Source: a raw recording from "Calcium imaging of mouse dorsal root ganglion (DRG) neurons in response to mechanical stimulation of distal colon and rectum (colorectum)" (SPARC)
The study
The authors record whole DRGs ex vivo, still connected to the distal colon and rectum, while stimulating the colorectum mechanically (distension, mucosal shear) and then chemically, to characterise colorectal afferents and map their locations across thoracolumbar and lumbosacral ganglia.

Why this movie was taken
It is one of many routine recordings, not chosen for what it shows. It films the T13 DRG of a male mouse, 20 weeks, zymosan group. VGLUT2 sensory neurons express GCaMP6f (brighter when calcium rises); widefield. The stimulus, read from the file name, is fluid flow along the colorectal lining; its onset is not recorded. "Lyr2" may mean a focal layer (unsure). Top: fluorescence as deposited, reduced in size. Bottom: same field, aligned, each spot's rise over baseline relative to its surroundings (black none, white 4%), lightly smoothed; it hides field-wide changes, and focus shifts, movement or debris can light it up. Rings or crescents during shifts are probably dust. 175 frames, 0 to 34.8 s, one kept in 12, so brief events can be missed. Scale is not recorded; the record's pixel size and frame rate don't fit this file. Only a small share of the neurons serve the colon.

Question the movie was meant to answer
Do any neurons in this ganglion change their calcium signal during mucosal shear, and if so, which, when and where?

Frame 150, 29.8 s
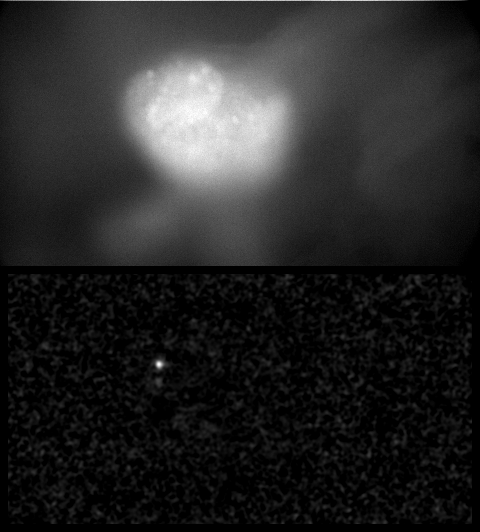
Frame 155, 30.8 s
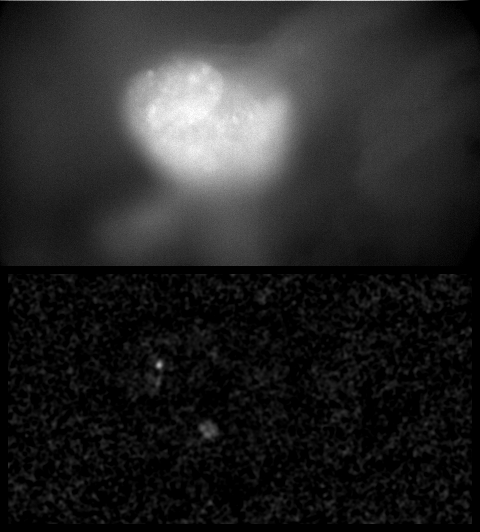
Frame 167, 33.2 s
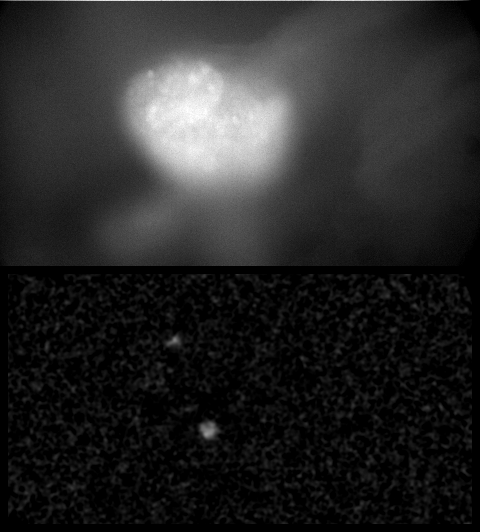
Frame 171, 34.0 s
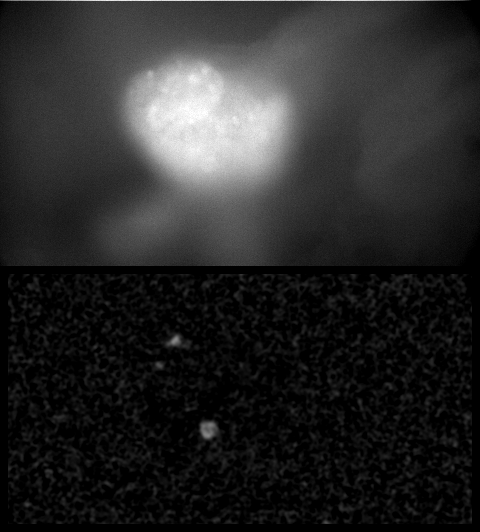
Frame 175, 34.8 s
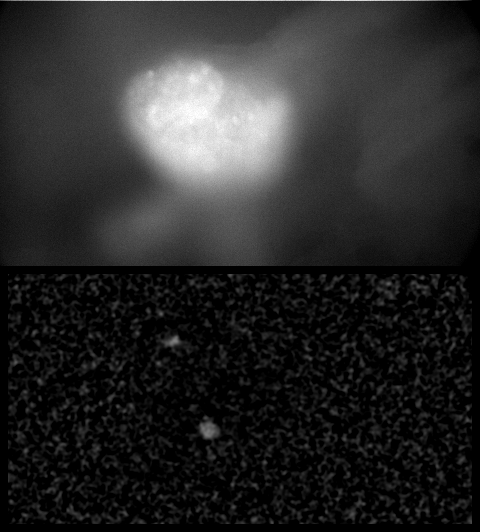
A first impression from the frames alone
A large soma-like disc steps up to a nearly flat calcium plateau and is still up at the end. Seen: the disc is distinct by 30.8 s, brighter by 31.8 s, then nearly constant to 34.8 s. It is more than twice as wide as the upper-lobe spots, has a fairly even top and a clear edge, and stays fixed in place. A fainter patch lies at about the same place at 4.8 and 7.8 s. Known: GCaMP6f dims over about a second once spikes stop, so several seconds without decay need continuing calcium entry. Inference: a large or defocused neuron has switched to tonic firing, or has a slow calcium plateau not made of separate spikes. Its steadiness contrasts with the jagged outer-flank cell. A particle settling in the light path could also give a fixed, even disc; the earlier faint rises at the same place weaken that reading.

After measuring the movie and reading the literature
Blurred spot in ganglion brightens and stays bright
In one of four recordings of this ganglion a blurred disc brightens by about 3% and stays bright for the last three seconds, most simply because an out-of-focus nerve cell is firing repeatedly, although firing itself was not tested.

Does a large disc in the lower ganglion step to a held calcium plateau, and what is it? Untested here: spikes, focus, stimulus timing and what follows the recording. The event itself is real, once: 1 disc in 1 of 4 recordings of this ganglion. In raw, aligned fluorescence it brightens from about 29.4 s, pauses near 2.1%, reaches 3.1-3.4% by 32 s and stays up for the remaining 2.8 s. None of 363 other windows comes close (largest 1.36%).

Could the processing have made it? The ratio panel did not: it is in the deposited pixels, below saturation, and the field dimming is additive and ends while the disc persists. The excerpting does matter: one frame in 12 and averaging over the disc could turn a rapid train into a smooth plateau, and plateau scatter equals baseline noise, so firing and a slow non-spike plateau are not separable.

The disc had lit up earlier, at 5.0, 7.4 and 9.8 s (3 events, 0.8-1.2%), fading in about a second each. That recurrence, and brightness where 3 of 3 profiled dust discs are dark, argue against a particle. Whether the disc follows the tissue is only suggestive. It shifted (+1.0, +0.7) px while the ganglion moved (+0.9, +0.4); 0 of 19 synthetic camera-fixed discs shifted that far in y against 9 of 19 tissue-moving ones, but with another baseline it was 2 against 4. Texture near the disc shifted only 0.14 px, in a nearly featureless area. My earlier 2.5 SD was too strong.

Its size probably misleads. It is 17 px wide with a flat top, against about 4-9 px for most active spots. Blur makes such a disc from an ordinary neuron; scale is unrecorded, so this is inference.

Holding 3% when the same disc faded within a second three times implies continuing calcium entry. Summing the earlier events needs about three per second. The nearest known result, PMC6513768, shows in this preparation that closely spaced spikes merge into a raised level whose height tracks rate; PMC7991386 reports the same above 0.5 Hz. Nothing beyond this single instance is left as new.

Held steps occur in other sources: 2 of 4 other movies, one source each, one an irregular patch and one partly saturated. The disc itself was silent in 3 of 3 other T13 recordings. The ganglion jumps at 5.2 and 27.2 s, perhaps flow on and off, but no link to shear or the colon is shown. The first reader's tonic-firing idea is the likelier half; the finding is ordinary.

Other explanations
1) Dust or a particle, about 0.07 (raised after the control). For: round dust of similar size exists here, and the tissue-motion test is weak; local texture near the disc shifted only 0.14 px, though that area is nearly featureless and may follow fixed camera pattern. Against: 3 of 3 dust discs profiled are dark (-3 to -8%) while this is bright; 3 earlier fading rises at the same place; a two-step rise; no dark disc there beforehand.
2) Focus shift or movement, about 0.03. The ganglion jumps at 27.2 s, but the rise starts 2.2 s later and is a single round disc, not a crescent.
3) Field dimming mishandled by normalisation, under 0.01: additive, over by about 33 s while the disc stays up.
4) Slow non-spike calcium plateau in a neuron, about 0.13. Lack of ripple is what it predicts; the early transients and two-step rise fit firing better. Not separable at one frame in 12.
5) Truly giant in-focus soma, about 0.03: nothing outlines such a cell in the mean image; scale unknown.
6) Non-neuronal cell, about 0.01: expression is limited to the VGLUT2-Cre lineage.

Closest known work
PMC6513768 (opened in part), nearest: same preparation, L5-S1, with simultaneous intracellular recording. Same: spikes resolved up to 4 Hz, only a raised level at 8 Hz whose height estimates rate; planes 50 um apart needed. Differs: electrically driven, other ganglia.
PMC7991386 (opened): same laboratory and preparation, includes T13; raised level above 0.5 Hz. Differs: evoked responses, no zymosan.
PMC11017743 (opened in part): spontaneous DRG calcium activity in inflamed mice, mostly blocked by nerve lidocaine, revealing true baseline. Differs: in vivo L4, paw/joint inflammation, GCaMP6s.
PMC6709205 (abstract only): GCaMP6s transients in large parvalbumin DRG neurons.
Left as new: only that this one source in this one recording did it.

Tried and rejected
Withdrawn: my first claim that a camera-fixed spot is disfavoured at 2.5 SD in y and 1.9 SD in x. Synthetic discs show the true scatter is larger (about 0.63 px in y, 0.95 in x), so about 1.6 SD in y and nothing in x.
Failed control: fitting disc shapes to dust did not converge usefully; cross-correlation of four dust-containing patches gave dy -0.04, 0.22, 0.14 and one failure of 3.1 px.
Rejected: Lyr1_3_S and Lyr2_3-S as simultaneous two-camera views (motion correlation 0.98 in y). Residual motion away from the steps is uncorrelated (0.04, -0.19), 4 of 5 shared positions have different traces (the fifth correlates at 0.93), and the background pattern matches at zero offset (0.925), so separate runs on one camera are more likely. If they were simultaneous, absence in Lyr1 would count against a cell.
Literature searches in checks found no report of this exact event.

